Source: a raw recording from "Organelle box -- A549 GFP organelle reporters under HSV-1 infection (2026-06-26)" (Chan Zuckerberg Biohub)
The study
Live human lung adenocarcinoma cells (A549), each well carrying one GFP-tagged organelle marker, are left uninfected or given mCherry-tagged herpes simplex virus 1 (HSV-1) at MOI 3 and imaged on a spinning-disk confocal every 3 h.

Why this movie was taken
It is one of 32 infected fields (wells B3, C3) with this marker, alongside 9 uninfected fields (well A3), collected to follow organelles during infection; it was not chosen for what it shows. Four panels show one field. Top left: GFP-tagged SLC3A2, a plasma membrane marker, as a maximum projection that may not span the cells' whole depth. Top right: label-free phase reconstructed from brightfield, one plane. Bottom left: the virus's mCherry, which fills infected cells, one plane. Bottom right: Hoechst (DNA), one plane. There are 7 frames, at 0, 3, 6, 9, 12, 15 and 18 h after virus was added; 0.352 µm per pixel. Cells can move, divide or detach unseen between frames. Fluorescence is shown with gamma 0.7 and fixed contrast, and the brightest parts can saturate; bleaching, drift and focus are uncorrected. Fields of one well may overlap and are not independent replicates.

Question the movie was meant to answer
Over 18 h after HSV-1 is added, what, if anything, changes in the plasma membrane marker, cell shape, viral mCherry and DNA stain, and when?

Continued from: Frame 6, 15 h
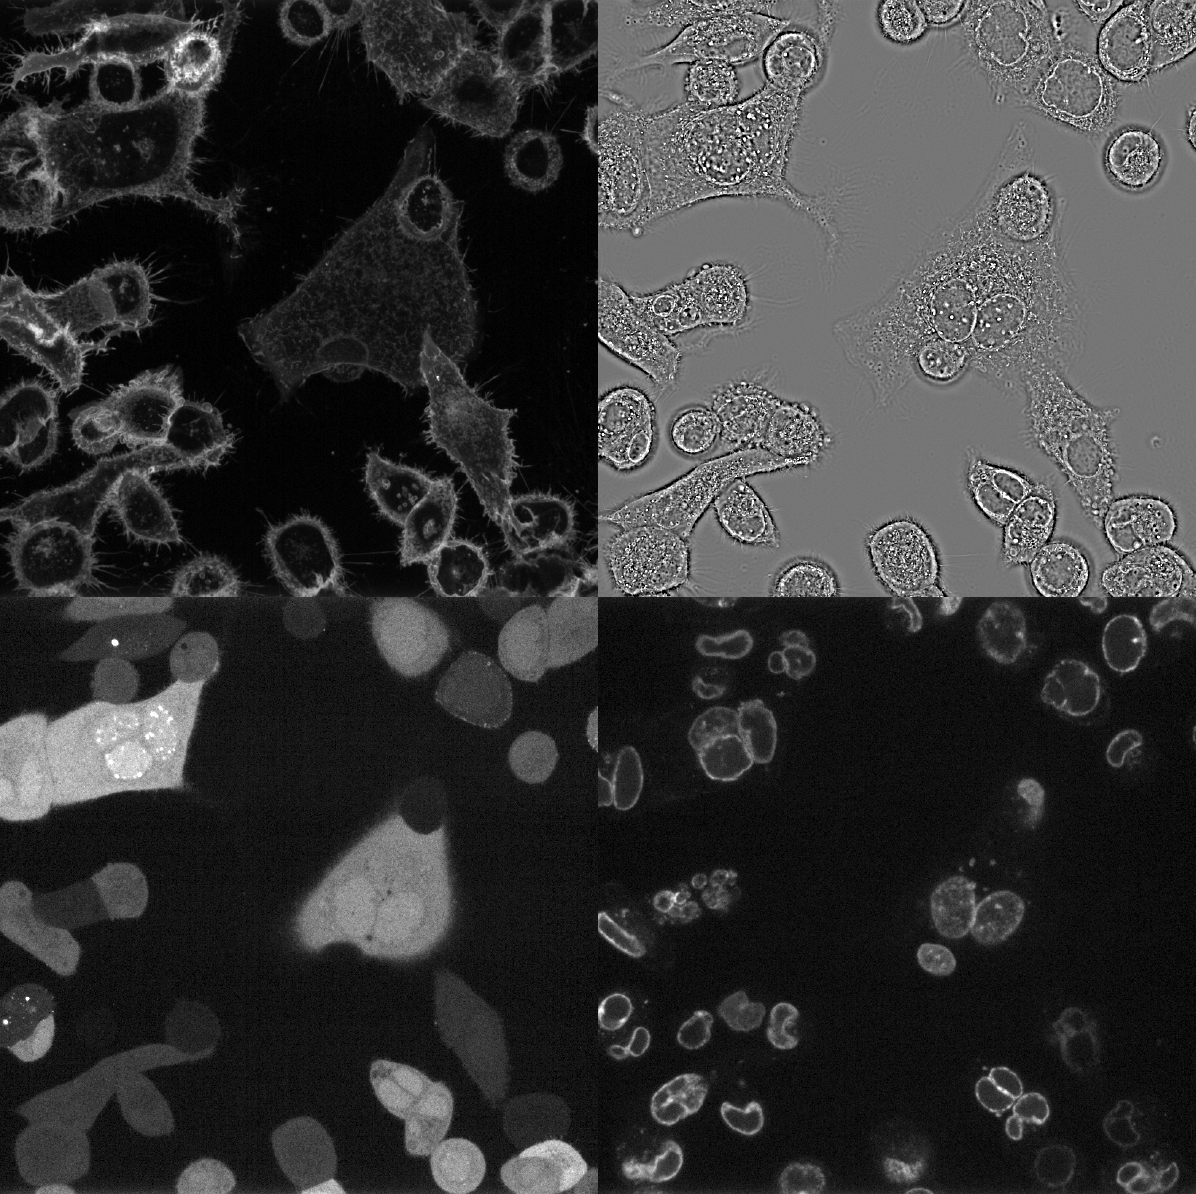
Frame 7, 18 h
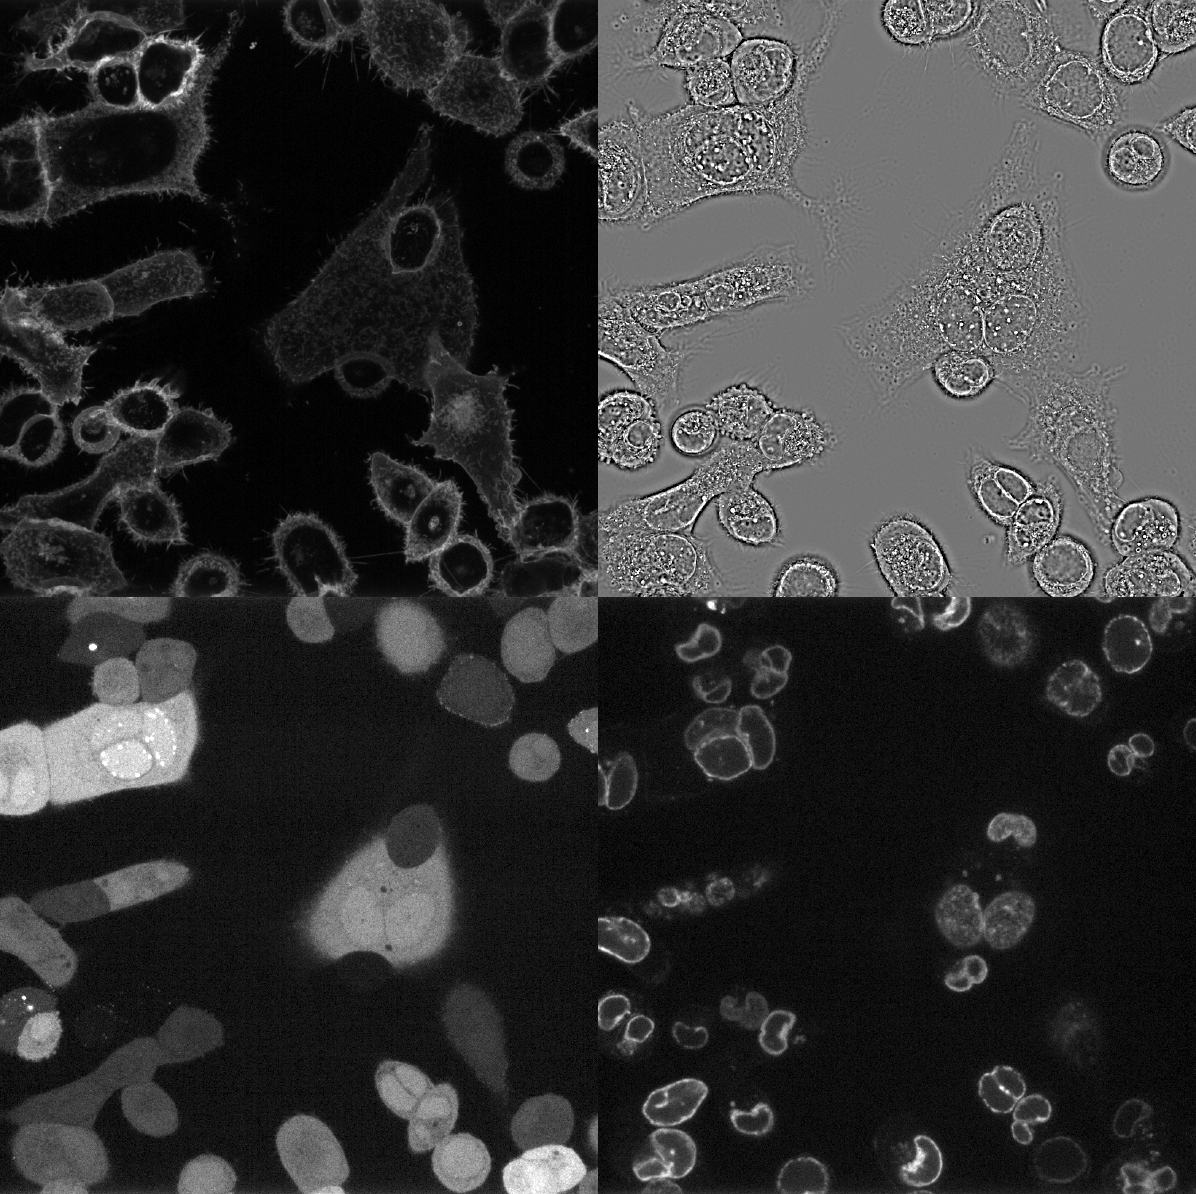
Viral gene expression is still rising, mainly in late starters, and mCherry is now detectable over nearly all the area cells cover. One of the two rounded cells above the brightest cell and the rounded cells along the lower edge gain mCherry, while the binucleate cell changes little. Two small cells pressed against the binucleate cell remain far dimmer than it, though both are brightening. Each has its own SLC3A2 outline, so the contents have not visibly mixed.

In the brightest cell, puncta line the two rim-stained nuclei and are fewest in the third, whose DNA is still filled and patchy; their identity is unknown. The binucleate cell keeps filled, patchy DNA, and both upper-island nuclei now look blurred or patchy instead of cleanly rimmed; focus could explain these, and sharp rims persist in many other cells, including the lower-right group.

Adhesion remains dynamic: one lower-left rounded cell has flattened, and the brighter partner of the abnormal pair has elongated. An SLC3A2-marked border matches their sharp mCherry step, supporting two separate cells.

SLC3A2 still outlines surfaces, with no widespread lysis, but across cell-covered area it is about a third dimmer than at 6 h, and a continuously flat upper-island cell has lost more than half its signal. Uninfected cells keep theirs and fill most of the field, so the marker's decline and the lasting loss of spreading go with virus exposure; individual cells can still respread.

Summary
HSV-1 delivers its genome to the nucleus and uses the host cell's machinery to express and copy it, so mCherry reports when each cell starts expressing viral genes. No cell showed mCherry at 0 or 3 h. It covered about a sixth of the cell area at 6 h, half at 9 h, 70% at 12 h and nearly all at 18 h. The stagger could reflect unequal virus uptake, slower expression or later secondary infection; onset spread over more than 3 h is known for HSV-1 [PMC5671993].

Cell shape changed first. Some cells contracted and blebbed by 3 h, and the main collapse came between 3 and 6 h, when cells shrank from 76% to 55% of the field. Several later respread, including the strongly expressing binucleate cell, but cover was still only 44% at 18 h. Uninfected fields instead filled to over 90%.

DNA drew into rims in a few nuclei at 6 h and about three in ten from 12 h, as expected if replication compartments displace chromatin. By 12 h, mCherry was enriched in nuclei of the most advanced cells. SLC3A2 kept outlining the cells but dimmed, with no widespread lysis.

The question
The movie, read with three uninfected and two other infected fields, largely answers this. Reporter: absent at 0–3 h, first seen at 6 h, in most cells by 12 h and still rising at 18 h. Shape: contraction begins by 3 h, peaks between 3 and 6 h and recurs in infected fields only, so it goes with virus exposure although it precedes mCherry and tracks it poorly cell by cell; what in the inoculum or infection triggers it is unresolved. DNA: rims rise from 6 h and are rare without virus, although single nuclei (the binucleate cell's and the upper island's) changed inconsistently in one plane. SLC3A2: signal over cell-covered area falls by about a third from 6 to 18 h and is stable without virus, so bleaching alone is unlikely. Missed cell tops may exaggerate this, but a flat cell dims too. Host shutoff, which lowers many host proteins late in HSV-1 infection [PMC7539533], is a probable cause, untested here. The infected fields come from two wells and the uninfected from one.

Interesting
1. Nuclei that appear to share the brightest cell's cytoplasm progressed unequally. The large one had rimmed DNA at 6 h, a second cleared from 9 h, and the third stayed filled and patchy to 18 h, when puncta lined the two rimmed nuclei and were fewest in the third. Viral genomes may start independently in each nucleus. Moderately sure of the difference, less of the cause. Test with ICP8 staining and genome labelling in z-stacks.

2. Small cells set into the binucleate cell's outline stay far dimmer than it at 15–18 h. At the lower left, a bright cell curves round a dimmer one at 15 h but looks nested in it at 18 h; that exchange favours indentation or overlap over entosis-like engulfment. Test with 3D membrane imaging and ROCK inhibition.

3. The binucleate cell blebbed, then respread as mCherry rose, suggesting a transient rise in contractility compatible with viral expression. Sure of the recovery if tracking is correct, unsure of its trigger. In other cells, vhs suppresses integrin-adhesion genes [PMC7925104], which could weaken adhesion. Test with UV-inactivated virus, a vhs mutant and myosin inhibition, imaged every few minutes.

